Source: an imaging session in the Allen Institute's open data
# Strongest the second time: somatostatin cells in two visual areas of a mouse

Cortical neurons often respond most to the first appearance of a picture and recover when given a rest. The inhibitory cells described here did otherwise. When one picture replaced another in a stream of flashes, they responded more to its second flash than to its first, and only then adapted. When a flash was left out, their next response appeared weaker. They were almost silent in front of a blank screen, even while the mouse ran, and reached their highest activity during a continuous film.

The same cells held two other surprises. Their picture preferences changed more between running and standing than they did over half an hour, apparently in large part because the eye moved. And a small minority behaved in reverse, active in the blanks and suppressed by every picture.

## The cells and the experiment

Somatostatin (Sst) cells are one of the main classes of inhibitory neuron in the cortex. Other work has shown that they collect excitation from nearby pyramidal cells and return inhibition, mostly to the dendrites of those cells. Their excitatory inputs facilitate, growing stronger with repeated use, which makes their inhibition arrive late (Stachniak et al., 2023, in the cortex serving touch). They also inhibit, and are inhibited by, a second class of interneuron, the VIP cells. The two classes favour opposite conditions: strong stimuli for Sst cells and faint ones for VIP cells (Millman et al., 2020).

This account rests on one 75-minute session from the Allen Institute, in a male mouse 20 weeks old. Its Sst cells made the calcium indicator GCaMP6f, which brightens when a cell fires. A two-photon microscope sampled them about 11 times a second at three depths, from roughly 150 to 300 micrometres, in each of two areas: primary visual cortex (V1) and the neighbouring lateromedial area (LM). There were 82 usable cells, 38 in V1 and 44 in LM.

The mouse had learned to report picture changes for water, but on this day it only watched, without reward. The eight photographs were not those it was trained on, but it had met them in six earlier sessions. For an hour, a picture appeared for a quarter of a second, every three quarters of a second, against grey. It changed to another 356 times, and 175 flashes were left out. Five minutes of grey came before and after, followed by ten showings of a 30-second film. The mouse was free to run on a wheel and did so during 47% of the flashes.

Seventy-nine cells were excited by at least one picture, and most numbers below refer to them. A "response" is the new fluorescence that a flash adds, allowing for the fading glow of the previous one.

## 1. The second flash outdoes the first

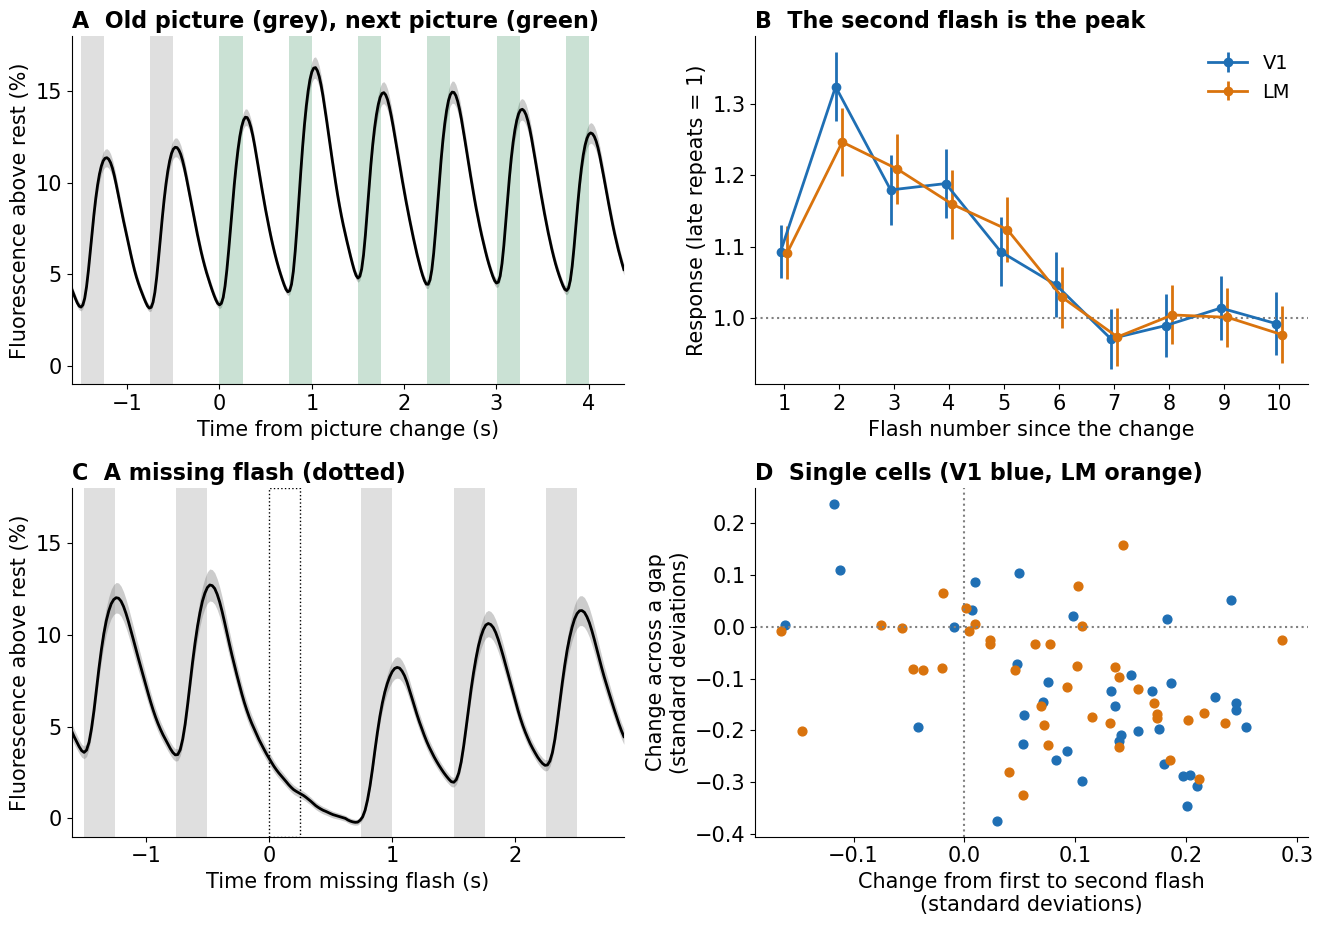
A change of picture raised the population response by only 12% over the preceding flash. The second flash of that picture then drew a response 18% larger than the first (95% confidence interval, 13 to 23%). After this peak the response ebbed, settling by about the seventh flash (panels A and B). The second flash beat the first in 66 of 79 cells. The gain was statistically reliable in about half of all cells, and only three reliably declined.

The gain was 21% in V1 and 15% in LM, and it appeared for seven of the eight pictures. It did not need a startled burst of running, since it was similar whether the mouse stood still or ran through both flashes. Leftover calcium can make the indicator brighten more to a repeat, but a gain of 14% remained when cells began both flashes equally bright.

The diffuse glow of labelled fibres around the cells behaved differently. It jumped by about 40% on the first flash and hardly further on the second, so stray light cannot explain the gain. Those fibres include Sst axons, however, so the inhibition delivered may not follow the cell bodies.

In the cell bodies, the first flash fell short mainly at its start. Between 50 and 150 milliseconds after onset, a changed picture drove the cells no harder than the worn picture it replaced. Only later, at 200 to 350 milliseconds, did it pull ahead, by 23%. On the second flash, the early part of the response jumped by 29%.

A probable explanation combines two processes. Pyramidal cells respond strongly to a changed picture and then adapt, which would give the slow decline. Their synapses onto Sst cells need recent use to work well, which would hold back the first response. The second flash would find the input still strong and the synapses primed. This is an interpretation, because neither pyramidal cells nor synapses were recorded. A brief burst of VIP inhibition at each change could produce the same shape.

## 2. A pause seems to weaken the next response

When a flash was left out, the picture-driven population simply faded to rest (panel C). It gave no substitute response at the expected time. The end of the whole hour looked the same: activity fell away within about a second, without a rebound, although the mouse kept running.

The flash after a gap drew a response 25% smaller than the flash before it (confidence interval, 17 to 32%). Responses fell in 63 cells and rose reliably in only one. The mouse slowed a little around gaps, but the loss remained during continued running (21%) and continued stillness (27%). Responses ebb with repetition anyway, and allowing for that leaves a loss of about 20%, with no clear deficit one flash later.

This result is less secure than the second-flash gain. Fluorescence rises by about the same amount before and after a gap, and the loss appears because an ordinary response must also climb against the falling tail of its predecessor. Plausible allowances for that tail give losses of 18 to 32%, part of which may be the indicator losing its boost from leftover calcium. On no measure did rest reliably enlarge the response.

Cells that gained most on the second flash tended to lose most across a gap (rank correlation −0.41; panel D). One process could account for both if priming survives half a second of grey but partly fades over a second and a quarter. VIP cells again offer an alternative. They are known to ramp up when a familiar picture is omitted (Garrett et al., 2020) and could still be inhibiting Sst cells when the picture returns.

## 3. A film recruits the population, but one passage leaves it silent

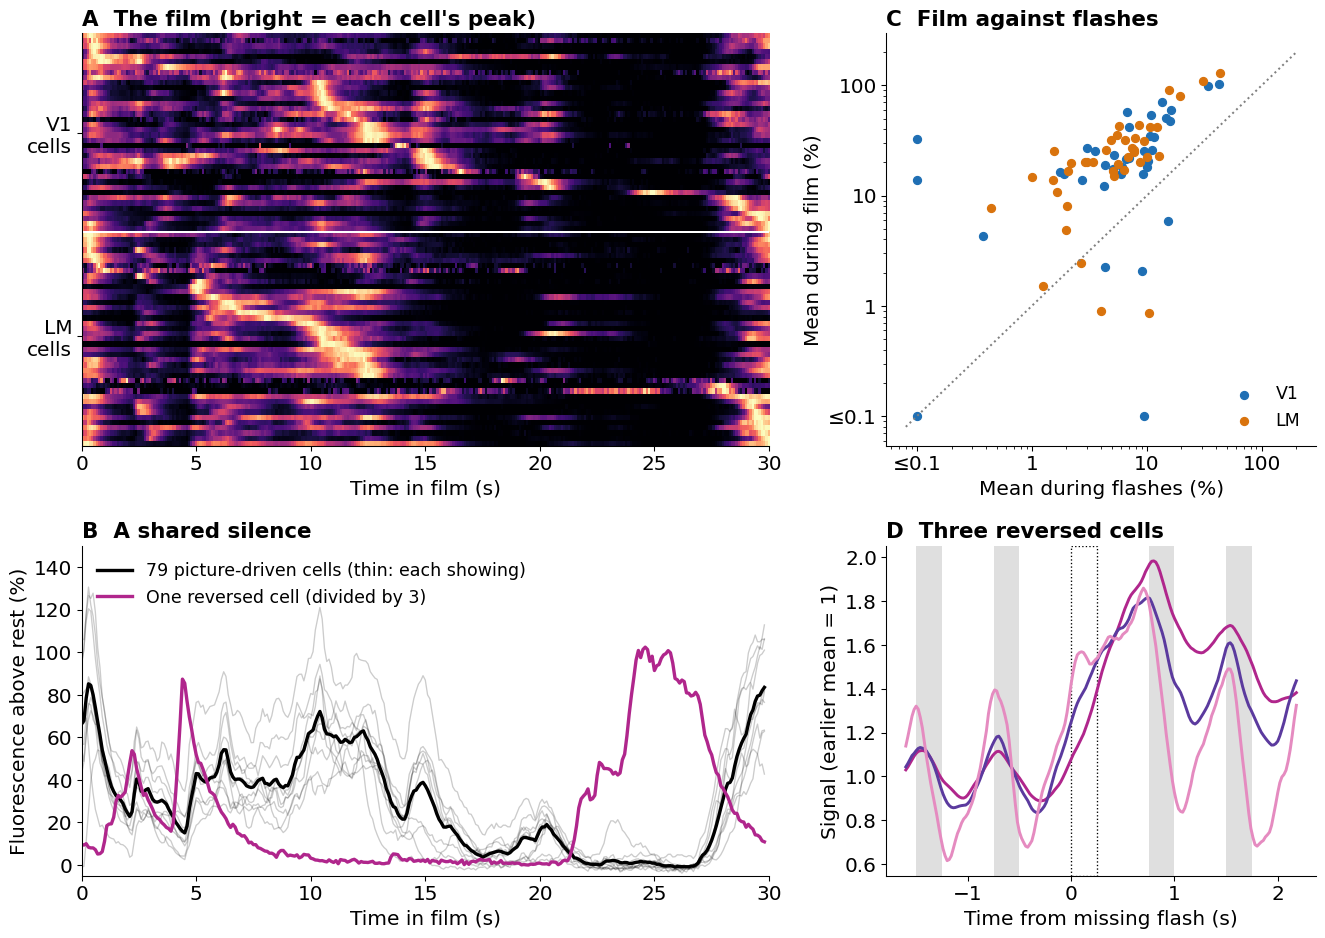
On steady grey, the median cell produced about one detectable calcium event every two minutes. That rose to five a minute during the flashes and 28 a minute during the film. Although the film took up less than 7% of the session, 67 of the 82 cells reached their brightest moment in it.

Average activity was higher in the film than in the flashes for 71 of 79 cells, by a median factor of 3.4 (panel C). This need not mean that motion is special, because the film was on screen three times as much of the time. Compared with late flashes, and with the mouse running in both, the factor fell to 2.0. Some cells, however, were plainly missed by the photographs. Two shallow V1 cells brightened by about 1% to their best picture, yet by 160% and 420% at their best moments in the film. Five other cells, each devoted to a single photograph, were less active in the film than in the flashes.

Cells followed the film faithfully, with a median correlation of 0.94 between their averages over alternate showings. They peaked at different moments but shared one silence (panels A and B). Between seconds 5 and 13, about half of the cells were above a quarter of their own peak at any instant. Activity then waned in stages, and between seconds 22 and 26.5 only 2% were. This lull came on every showing and in both areas, although the mouse ran faster in it than in the busy stretch.

A moving natural scene therefore does not guarantee Sst activity. Given these cells' known preference for large, strong stimuli, that passage probably offers little contrast or movement in the part of the screen they see. That is a guess, since the film's frames were not available.

## 4. Three cells in LM work in reverse

Three of the 44 LM cells were suppressed by all eight pictures and recovered between flashes. When a flash was missing, they kept climbing to nearly twice their usual signal, until the next picture cut them off (panel D). On steady grey they produced 13 to 60 events a minute, against half an event for the median picture-driven cell, and they averaged nearly as many during the hour of flashes. One of the three is a small profile that may be a dendrite. V1 had no equally clear example, but the numbers are too small to establish a difference between the areas.

The brightest of the three surged when the hour of flashes ended, and it filled the film's shared lull strongly on five of the ten showings. Yet the reversed cells were not a uniform group. This one was 2.4 times as active during running, whereas another dropped to about a third.

Their pattern resembles that reported for VIP cells viewing familiar pictures (Garrett et al., 2020). It need not signal expectation, since a cell released from suppression will climb whenever grey lasts longer. The obvious mechanism would be inhibition from the picture-driven Sst cells, but the evidence does not support it. For a given picture and behavioural state, stronger responses in the majority did not bring deeper suppression (correlations were near zero or positive). These may be a distinct Sst subtype or cells of another class. This mouse line labels a few percent of other interneurons, although those identified were fast-spiking parvalbumin cells, not VIP cells (Hu et al., 2013).

## 5. Running amplifies vision but does little alone

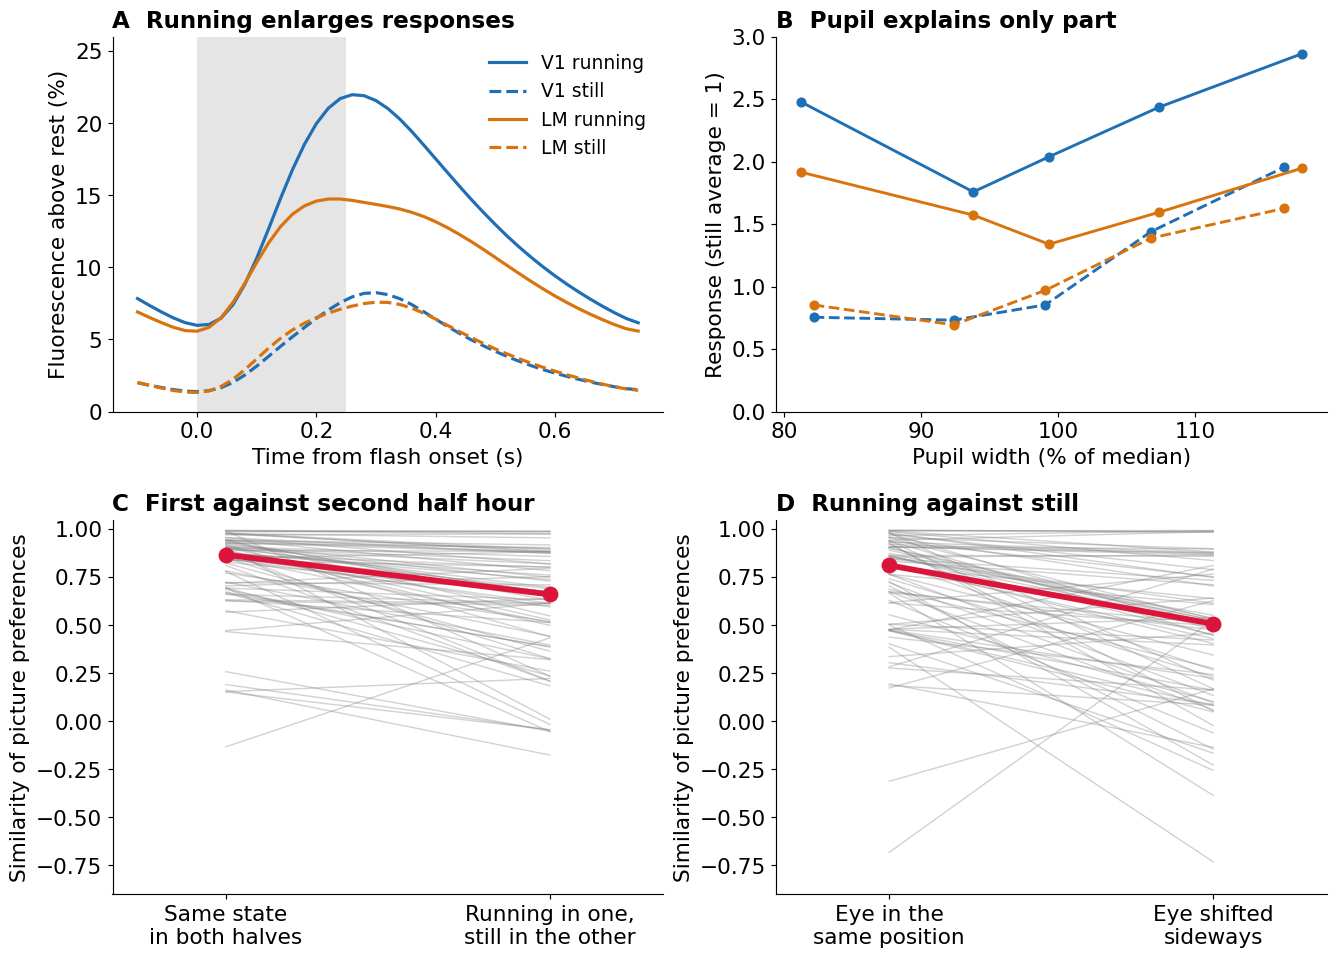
Running multiplied the flash response by 2.3 in V1 and 1.6 in LM (panel A). Sixty-six cells were reliably enhanced and four were reduced. The difference between the areas largely vanished when eye position was matched, which left a gain of three- to fourfold in both. During the flashes, running added 5.7% to the median cell's fluorescence. On the grey screen it added only 0.3%. That contrast also argues against movement of the brain as the source of the signal.

Arousal probably accounts for part of the gain (panel B). In the stationary mouse, responses with the widest pupils were 2.5 times those with the narrowest in V1, and 1.9 times in LM. At matched pupil size, running still added something, though in LM the margin was slim once the pupil was wide. Responses during running also grew by about 45% from the first third of the hour to the last, as the pupil widened. Responses during stillness stayed level.

A simple account of locomotion has VIP cells switching Sst cells off. Earlier work found that this holds in darkness but fails with large visual stimuli, when running strengthens Sst responses (Dipoppa et al., 2018). This session agrees, in LM as well as V1. It differs in one respect: that study also found Sst activity rising with running on a grey screen, which was barely detectable here. The likely mechanism is that running strengthens the pyramidal input to Sst cells enough to outweigh any added inhibition. Without a stimulus there is little input to strengthen.

## 6. Preferences outlast the hour but shift with the eye

These cells did not report a simple sum of visual activity. The median cell responded to three of the eight pictures at more than half its best response, and 19 cells did so to only one. Every picture was the favourite of at least six cells.

Single responses were sparse and uneven. On an average flash, about a fifth of cells gave a response that stood clear of their fluctuations on grey. Even its best picture drew such a response from the median cell only about half the time, and the strongest tenth of flashes supplied nearly half of its summed response. Cells fluctuated largely independently, with average pairwise correlations of 0.1 to 0.2. Together they were precise: the picture on a single flash could be identified 99% of the time during running and 81% during stillness, where chance is 12.5%.

Preferences were durable. A cell's profile across the eight pictures correlated at a median of 0.87 between the two half hours, provided the mouse was in the same state. Comparing running in one half with stillness in the other lowered this to 0.66, with a drop in 69 of 79 cells (panel C). Simple amplification would have preserved the shape of the profile.

The eye offers an explanation. During running it held a fairly consistent position. During stillness it sometimes stayed there and sometimes sat to one side, by about an eighth of the pupil's width. With the eye in its running position, still and running preferences agreed at 0.81. With the eye displaced, they agreed at only 0.51 (panel D). The two kinds of stillness had similar pupil sizes and came at similar times. Yet with the eye displaced, responses were also about 2.5 times larger, an increase seen for all eight pictures and in 71 cells.

Probably each Sst cell draws on a small enough part of the scene that a modest eye movement changes what it sees. Much of what looks like retuning by behavioural state could then be a shift of the picture on the retina. Such a shift does not readily explain larger responses to every picture, however, so eye position may also mark some internal state that the pupil misses.

## 7. LM rises faster than V1, and some of its cells mark the picture's end

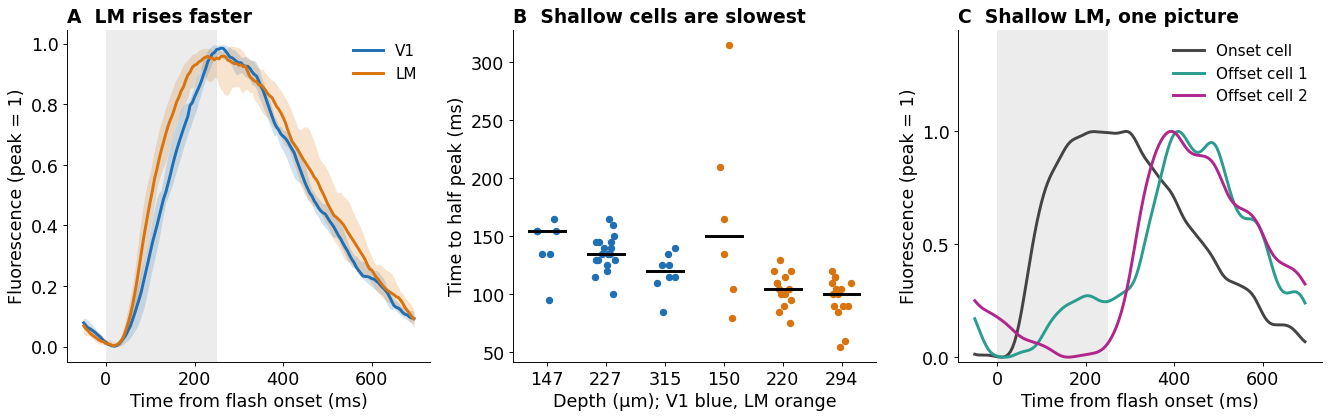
LM is usually placed one step after V1 in the visual hierarchy, yet its Sst cells responded faster. Both populations began to rise at about 50 milliseconds. Among clearly responding cells, the median time to half of the peak was 105 milliseconds in LM and 135 in V1 (panel A). LM led during both running and stillness, and for most pictures. The lead exceeds the roughly 12-millisecond uncertainty in timing between the imaged depths, and fluorescence decayed equally fast in both areas.

Depth seemed to matter too, although each shallow group held only six such cells (panel B). In V1, the half-peak time shortened from 155 milliseconds in the shallowest cells to 135 and then 120 in the deepest. In LM the values were 150, 105 and 100, so its lead came from the two deeper groups.

The shallow LM group was slow partly because it responded to a different event. Seven cells gave a distinct burst after a picture disappeared, with fluorescence peaking about 150 milliseconds after its end in the clearest examples. All seven were in LM, and four lay along one side of its shallowest field of ten cells. One responded almost only to disappearance, while another cell at the same depth responded promptly to the onset of the same picture (panel C).

A faster rise does not mean that visual signals reach LM first. Its Sst cells may receive a more transient input, while those in V1 build up through the flash. The offset cells may share a patch of the scene where the return to grey is itself a strong change in brightness. Both ideas are guesses, and with one site per area, a difference between areas cannot be separated from a difference in the part of the screen each site viewed.

## What this suggests about the circuit

In this mouse, Sst activity was greatest when visual input was under way and the animal was active. A changed picture raised it, but drew the full response one flash late. If calcium in the cell bodies tracks the inhibition these cells deliver, restraint on pyramidal dendrites lags behind a change, is firmest on the first repeat and relaxes over the next few seconds.

That proposal was not tested here, and the surrounding fibres showed no such lag. Nor can one session show how much depends on learning. Sst responses are known to grow as a stimulus becomes familiar over days (Hayden et al., 2021), so the same cells may have behaved quite differently when these pictures were new, or when noticing a change earned water.

